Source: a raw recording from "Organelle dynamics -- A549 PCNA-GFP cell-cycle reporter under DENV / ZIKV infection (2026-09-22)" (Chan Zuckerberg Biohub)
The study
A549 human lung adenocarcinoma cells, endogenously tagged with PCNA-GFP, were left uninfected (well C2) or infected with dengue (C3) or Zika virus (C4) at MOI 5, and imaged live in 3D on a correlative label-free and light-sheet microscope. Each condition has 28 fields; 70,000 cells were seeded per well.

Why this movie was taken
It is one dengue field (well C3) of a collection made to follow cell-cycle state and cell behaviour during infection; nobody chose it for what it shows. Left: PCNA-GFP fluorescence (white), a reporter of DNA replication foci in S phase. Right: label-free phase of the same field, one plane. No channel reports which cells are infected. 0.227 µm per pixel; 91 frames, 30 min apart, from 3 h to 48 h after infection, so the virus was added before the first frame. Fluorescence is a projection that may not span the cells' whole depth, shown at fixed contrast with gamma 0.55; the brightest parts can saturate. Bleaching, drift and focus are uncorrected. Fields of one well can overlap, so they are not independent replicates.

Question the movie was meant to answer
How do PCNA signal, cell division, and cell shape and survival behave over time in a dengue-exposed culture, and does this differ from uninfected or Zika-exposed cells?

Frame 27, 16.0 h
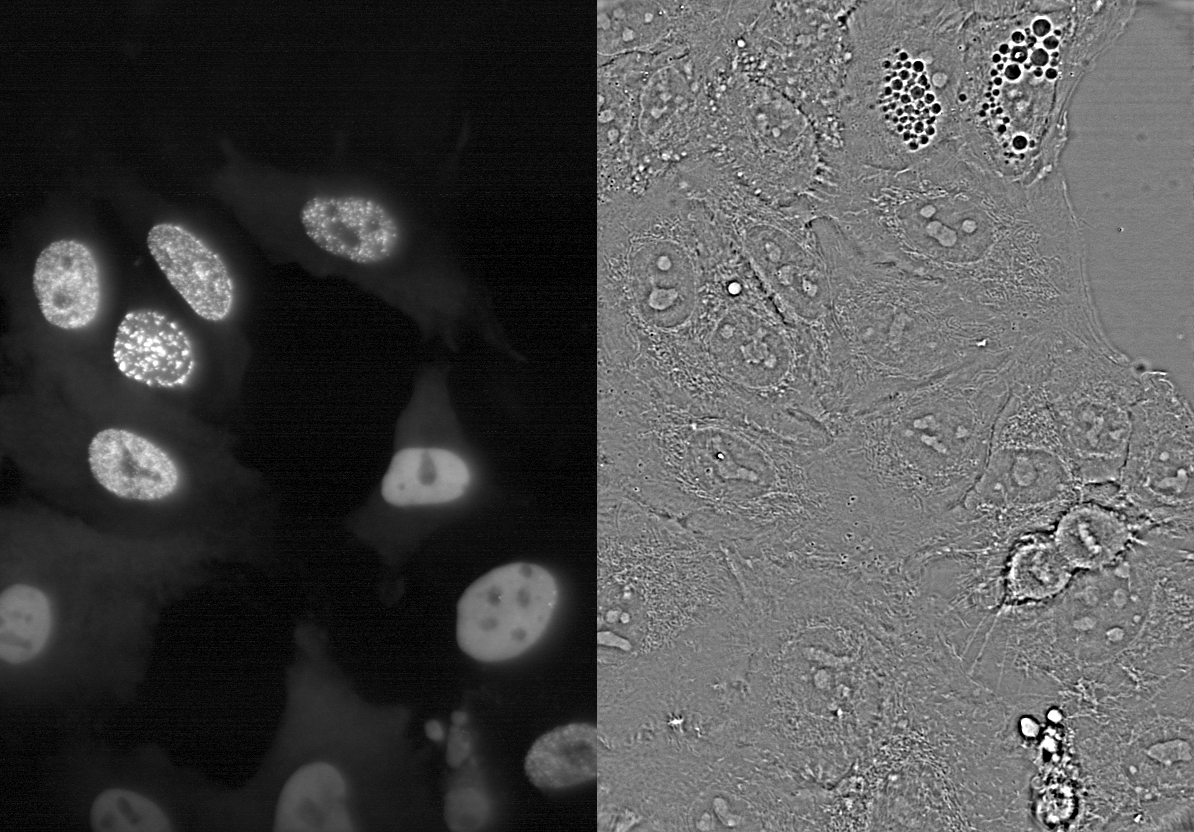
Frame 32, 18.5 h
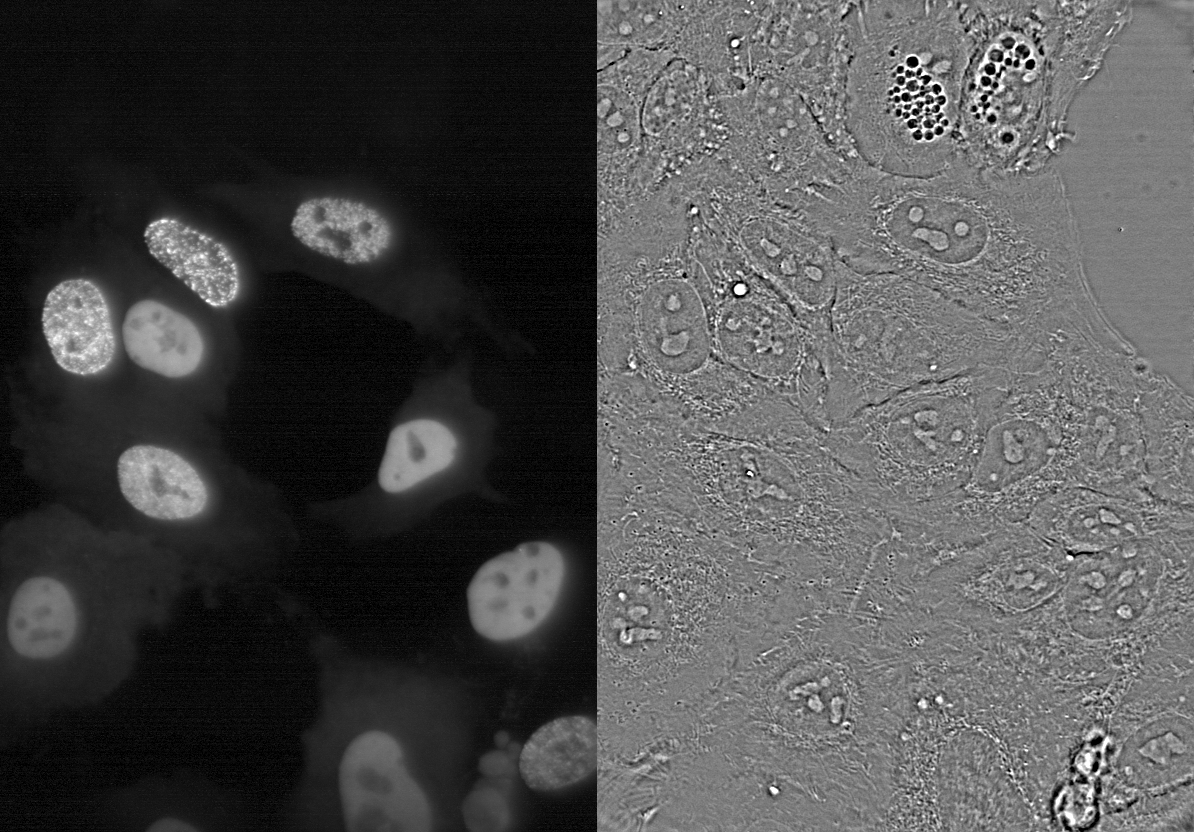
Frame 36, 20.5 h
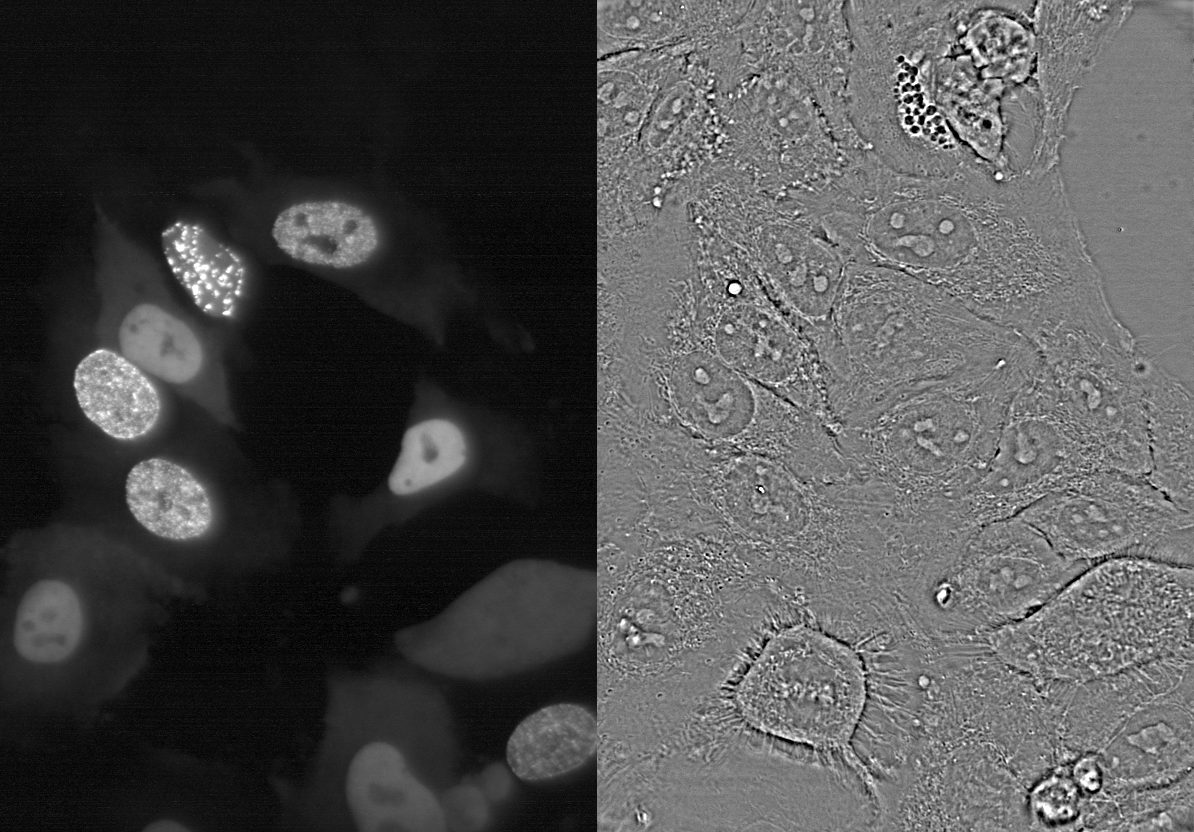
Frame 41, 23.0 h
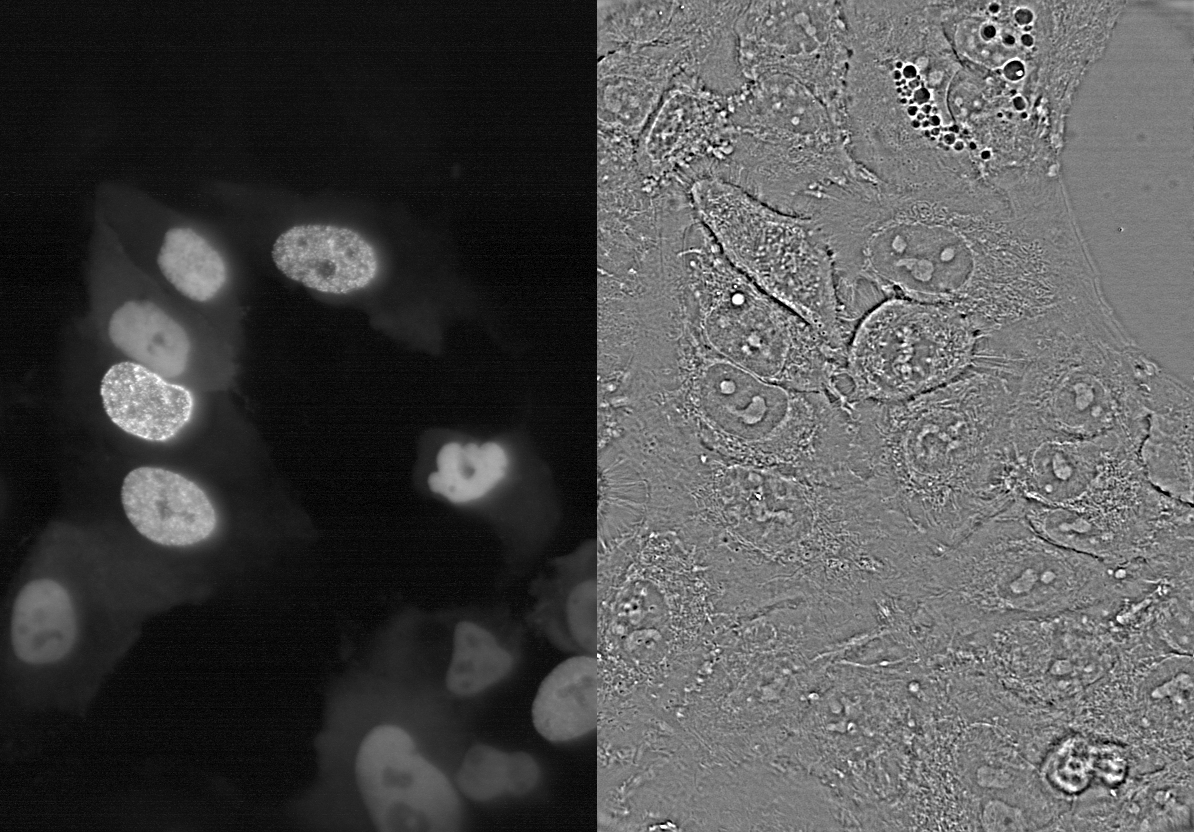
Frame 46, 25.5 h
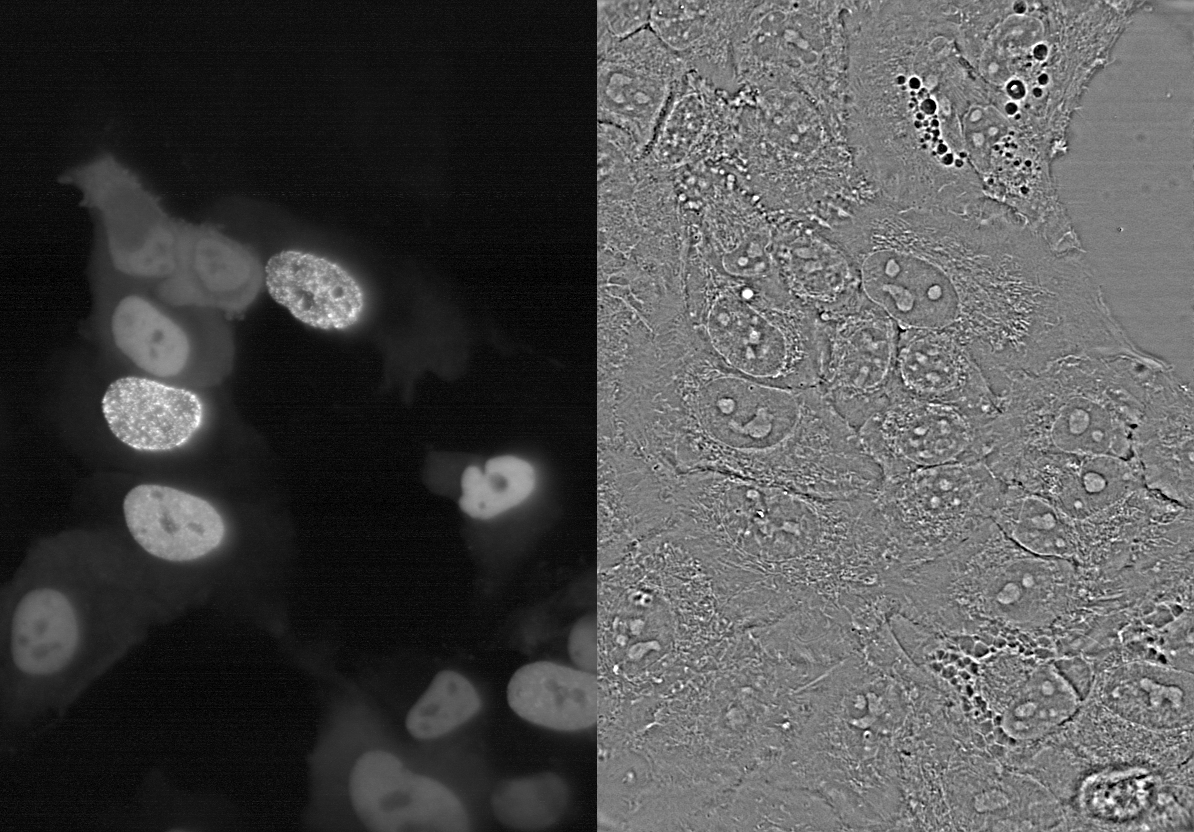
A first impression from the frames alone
No PCNA-positive cell is seen to start S phase after 16 h, and none is seen to divide after 24 h, while reporter-negative cells still divide at 46–48 h. Seen: smooth nuclei switch abruptly to foci at about 5, 10, 11, 12.5 and 16 h, and no further entry is visible in the remaining 32 h. About eight smooth PCNA-positive nuclei were present for part of that time; most stayed smooth until death. The last PCNA-positive mitosis is at 23.5–24 h. Cells that left S phase at about 22, 29 and 36 h never divide. Established: loss of G1/S cyclin–CDK activity or p53/p21 induction can stop entry into S phase. Inference: a G1/S stop may come before the death wave by roughly 12 h, so stalled cycling would be an early event rather than a result of dying. A field this small could also miss entries by chance, because few cells were at risk and many died.

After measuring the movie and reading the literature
Few cells start copying DNA late after dengue
In three fields of one dengue-exposed well, only 1 of 10 observed starts of DNA replication came after 16 hours, and 8 of those 10 cells lost their replication spots without the usual late pattern, whereas two uninfected fields kept showing new starts until about 42 hours.

Untested first: there is no EdU, DNA content, infection or damage marker, only one well per condition, and 3 of 28 dengue fields were measured. Cause and mechanism are inference.

A replicating cell gathers PCNA into foci, small at first and coarse late in S, and loses them on finishing. The first reader saw no PCNA-positive cell start S after 16 h and none divide after 24 h in one dengue field, and proposed an early G1/S stop.

The event list holds there: five entries, at 5, 10, 11, 12.5 and 16 h, and no true one later; the last mitosis seen is at 23.5-24 h. The cutoff is not exact for the well, as another field has an entry at 21 h. Over three dengue fields, 9 of 10 entries fall by 16 h (166 smooth-nucleus hours) and 1 of 10 later (387 h). Two uninfected fields show 13 clear later entries in 236 h, but only 1 in the first 82 h, and several are clustered, so rates are rough. Late dengue hours include G2-like, stalled and dead nuclei.

The G1/S reading may be too narrow. Before exit, texture rose to the late-S level in 8 of 8 uninfected entries with a usable exit (8 of 9 without my exclusion), but in 2 of 10 dengue entries. Of the other eight, about four faded and four dropped abruptly 10-13 h after entry; the abrupt ones could be ordinary exits with a weak late pattern. Three of the eight touch the frame edge for part of the time. One cell lost its foci for two frames and regained them while its neighbour kept its own, with nucleoli still clear, so focus is an unlikely cause. One cell stayed intact for about 28 h after losing foci, so death is not the whole cause. One G2-like cell failed to divide before dying; that is a single case.

Against this reading, the same test missed a Zika cell that had coarse foci and went on to mitosis, so it can give false negatives in lobed nuclei; two dengue cells did show the late pattern and one divided. Compression or a partial projection could hide faint foci in dim cells, though it would not remove entries across three fields.

I hold a fall in S entry at about 80% and an additional mid-S halt at about 50%. The nearest known result, from an abstract only, is PCNA removal and return under hydroxyurea (PMC11765805); SARS-CoV-2 also impairs S (PMC10104783, abstract only). No paper was opened, so novelty is weakly tested. A decisive test is EdU and DNA content with viral antigen at 16-24 h, scored blind in all fields.

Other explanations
1) G1/S stop alone, as the reader proposed, with the S exits normal but weakly patterned. For: entries cease; 4 abrupt exits at 10-13 h. Against: 4 fading cells, 1 cell that lost and regained foci. About 30%.
2) Chance and cohort clustering. For: 10 entries in total, clustered control entries, 1 in 82 h early in controls. Against: 1 in 387 h late against 13 in 236 h in controls. About 10% for the entry finding.
3) Consequence of dying. For: C3_0020 cell 3 and main cell 1 die about 5 h after foci vanish. Against: C3_0020 cell 5 stays intact for about 28 h and C3_0180 cell 6 stays smooth to 48 h. About 15% as sole cause.
4) Difference between wells unrelated to virus (density, phototoxicity). For: one well each. Against: uninfected cells keep cycling under the same schedule. About 10%.
5) Imaging: focus, depth of projection, bleaching, compression. Against: nucleoli stay visible and a neighbour keeps foci in the same frames. For: dim nuclei in C3_0180 and falling brightness of main 7 could hide faint foci. Under 5% for the entry finding, 10-15% for the fading cells.
These overlap and are not exclusive.

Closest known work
I opened no paper; only titles and abstract openings in search results were read, and no calls remain. Novelty is therefore weakly tested.
PMC11765805 (not opened), nearest: hydroxyurea causes rapid PCNA removal and later restart in single live cells. Same: PCNA leaves and returns. Differs: drug, not virus; 30 s resolution.
PMC10104783 (not opened): SARS-CoV-2 causes CHK1 loss, dNTP shortage and impaired S progression. Same: an RNA virus impairs S. Differs: virus, readout.
PMC9937006 (not opened): coronavirus polymerase and helicase, S-phase arrest. Differs: virus, method.
PMC10653888 (not opened): dengue and Zika stress response peaks at 24 h; translation arrest only with DENV4. A possible cause, no cell-cycle result in its abstract opening.
PMC9606669 (not opened): Zika causes double-strand breaks in neural progenitors.
What might be left as new: single-cell foci loss in mid-S in a dengue-exposed human culture, which my searches did not find.

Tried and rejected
First segmentation run left no output, replaced by a half-resolution version. Post-frame-27 dengue hits checked by crop: 1 real (C3_0020, frame 37), the others dying bodies, lost tracks or one resuming cell. An absolute 16 h cutoff was rejected by that entry. The below-0.1 exit rule triggers early (uninfected cell 49; Zika cell 71, whose track ends its foci reading while foci are visible in the clump), so durations of fading cells, such as 3-6 h, are not S lengths. The late-rise test fails on lobed Zika nuclei (0.14-0.15 in two, one of which went on to mitosis), so it can give false negatives; no Zika rate is claimed. PROJECTION AND DISPLAY: gamma was undone before measuring; saturated pixels at most 0.2%. A projection that misses part of a nucleus, or video compression, could blur faint foci in single dim cells, but cannot easily remove entries for a whole day in three fields while other nuclei show foci. Excerpting (3 of 28 dengue fields) can bias the counts.

